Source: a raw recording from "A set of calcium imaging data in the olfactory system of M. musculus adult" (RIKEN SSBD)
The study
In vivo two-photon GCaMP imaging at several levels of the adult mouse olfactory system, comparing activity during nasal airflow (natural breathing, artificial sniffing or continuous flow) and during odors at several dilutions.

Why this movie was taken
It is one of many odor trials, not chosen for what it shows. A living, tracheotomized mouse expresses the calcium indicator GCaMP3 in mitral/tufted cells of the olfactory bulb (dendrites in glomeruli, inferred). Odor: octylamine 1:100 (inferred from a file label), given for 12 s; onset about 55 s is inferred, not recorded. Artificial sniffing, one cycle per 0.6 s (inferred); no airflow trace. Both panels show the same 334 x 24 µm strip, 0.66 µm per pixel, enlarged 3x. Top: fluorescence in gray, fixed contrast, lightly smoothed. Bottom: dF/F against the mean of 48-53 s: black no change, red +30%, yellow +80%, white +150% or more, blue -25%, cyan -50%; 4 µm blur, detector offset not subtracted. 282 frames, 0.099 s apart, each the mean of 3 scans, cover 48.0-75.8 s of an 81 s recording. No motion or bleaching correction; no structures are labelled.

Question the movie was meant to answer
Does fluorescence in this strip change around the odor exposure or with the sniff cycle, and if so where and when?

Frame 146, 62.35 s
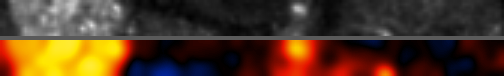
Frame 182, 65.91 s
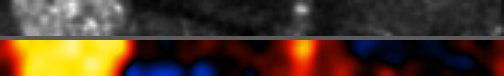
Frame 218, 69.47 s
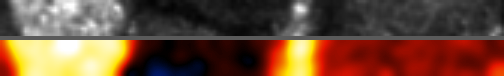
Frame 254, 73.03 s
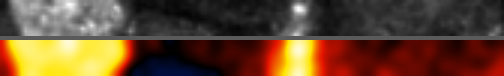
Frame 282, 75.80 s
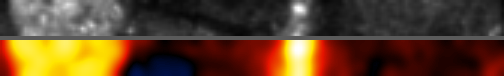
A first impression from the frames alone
Sniff-locked pulsing turns into a higher, almost smooth calcium level as odor should end. Seen: until about 66.9 s calcium swings about 33 points per sniff. From about 67.2 s, 12 s after response onset, the swing falls to 10-14 points and later to a few, while the cycle mean rises from about 100% to 120-130%. It is still 75-95% at 75.80 s. The notes record the same switch in three repeats. Established: GCaMP3 slows and smooths fast calcium changes, but here it dropped about 40 points in 0.3 s between odor sniffs, so slow indicator decay does not explain the plateau. Inference: a sticky basic amine held in mucus could drive receptors continuously. A less ordinary option is that strong odor partly silenced sensory-axon spiking by over-depolarizing the neurons, and falling concentration restored firing. Self-sustained tuft excitation is a third. The dim territory still follows the sniff, so airflow has probably not stopped, although its pattern could have changed.

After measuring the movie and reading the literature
Smell response gets steadier when odor should stop
In a mouse smelling a strong amine odor for 12 seconds, two responding spots in the brain's smell center pulse with every sniff during the odor, then in four of four repeats lose most of that pulsing just when the odor should end; one spot stays about level and the other climbs to about twice its odor-time average, for reasons not tested here.

Nothing here tests cause: there is no valve, odor or pressure trace, no blank, no other dilution. Seen are two responding structures in one field of one mouse, in four trials.

Mitral and tufted cells carry smell signals from bulb glomeruli to cortex, and under artificial sniffing their dendrites brighten with each odor-laden sniff. A large glomerulus (G1) and a narrow structure (G2) respond to octylamine 1:100 and pulse every 0.6 s. In four of four trials pulsing collapses about 12 s after onset: G1's swing halves at +12.28 to +12.38 s although onset varies by 0.3 s, and swings during and after the odor do not overlap. That ties the switch to the exposure; that it is the valve closing is inferred.

The second half of the observation needs narrowing. G1's mean rises only 14-18% in three trials and not at all in the fourth (ratio 0.98), then decays. G2 roughly doubles in all four (1.91-2.06), above its odor-period peaks.

The display is averaged from three scans, blurred and uncorrected for motion or detector offset. Three-scan averaging and blur apply equally before and after the switch, so they cannot create its timing; registration leaves it unchanged. Black level alters percentages, not order. A ceiling does not explain G1, which earlier swung at similar levels; it might hide G2's late ripple.

Clues to cause are mixed. The dim territory steps up in the +12.0-12.6 s bin in all four trials, far from G2 as well, while G1 is flat or falling. That suits lifted inhibition. But in two trials it was no longer clearly below baseline before the step, its later rise is largest next to G2, and in one trial G2 had already risen. Its 0.6-s rhythm persists, so air probably moves; its phase is 34-60 degrees different after the odor, though in two trials it was drifting earlier. A flow change stays a real rival.

I favor, at about 45%, retained odor giving tonic drive while inhibition or adaptation relaxes. It needs only known parts: tonic input and slow return (PMC8059884) and suppression growing with concentration (PMC11908152). Self-sustained firing and recovery from over-depolarization are not excluded.

Left as new against PMC8059884 is the switch within one structure from sniff-coupled to higher, uncoupled calcium. The record has no paper text and the likely source paper was not reachable, so it may already show this. Decisive tests: odor and nasal-pressure traces, valve blanks, a dilution series and sensory-axon imaging.

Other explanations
1. Airflow or valve change at odor end (shallower or continuous flow, leaking odor), about 20%. For: G3's sniff phase after the odor differs from the odor period by +34 to +60 degrees in 4 of 4. Against: in time-resolved windows the phase already drifts during the odor in trials 26 and 28, so it is not a clean step at offset; the 0.6-s rhythm persists at 0.105-0.151 in 4 of 4. Persisting rhythm does not prove normal airflow.
2. Self-sustained mitral/tufted firing (persistent discharge, afterimage), about 15%. For: lasts 8 s after sniff timing is lost. Against: G2 grows for 2-4 s to twice its odor mean rather than just persisting.
3. Over-depolarized sensory neurons recovering as concentration falls, about 13%. For: G2 above its odor peaks in 4 of 4. Against: G1 does not exceed its odor peaks clearly, and decline after first sniffs is equally explained by adaptation or inhibition; no axon or dose data.
4. Indicator decay, saturation, motion or display as whole explanation, about 5%. Against: checks. A ceiling could still hide ripple in G2.

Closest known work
Nearest opened: PMC8059884 (passages). Glutamate imaging on mitral/tufted dendrites shows inhalation-linked, tonic (uncoupled) and slowly returning signals, changing with concentration. Same: sniff-coupled versus tonic input, prolonged return after offset. Left as new: one structure switching from coupled to higher, uncoupled calcium at about the odor's end, not described in the passages read. Its reference list names Matsumoto 2009 (persistent mitral discharge) and Patterson 2013 (odor afterimage), which may already cover persistence; neither was read (PMC3761593 unavailable).
PMC11908152 (passages): mitral/tufted glomeruli often respond less at higher concentration. Differs: no offset plateau in passages.
PMC3578271 (passages): transient OFF responses in juxtaglomerular neurons. Differs: other cells, transient.
PMC4585128 (passages): 30-s odor lowers later responses by peripheral adaptation. Differs: no offset rise in passages.
PMC9352350 (passages): amine glomeruli, washing to limit odorant adsorption. Differs: no octylamine persistence found.
PMC5890244 (passages): sister cells and concentration, first sniff only.

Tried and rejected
Motion: registered traces unchanged. Repeated frames: none. Ceiling: rejected for G1, open for G2 ripple. Sniffing simply stopping: disfavored, G3 keeps a 0.6-s rhythm. 'Only the troughs fill in': fits G1, rejected for G2. G3's first step as stray light from G1: rejected, G1 falls or is flat then; later near-G2 rise partly stray light, not excluded. Clean phase step at offset: not supported, gradual drift in two of four trials. Reversed-phase ripple in G2 after odor: exceeds the off-period maximum in two of four trials only, not claimed. Between-trial odor build-up: no monotonic G2 baseline rise; G1 and G3 baselines do rise with a field shift. First motion script failed on an argument, rerun.

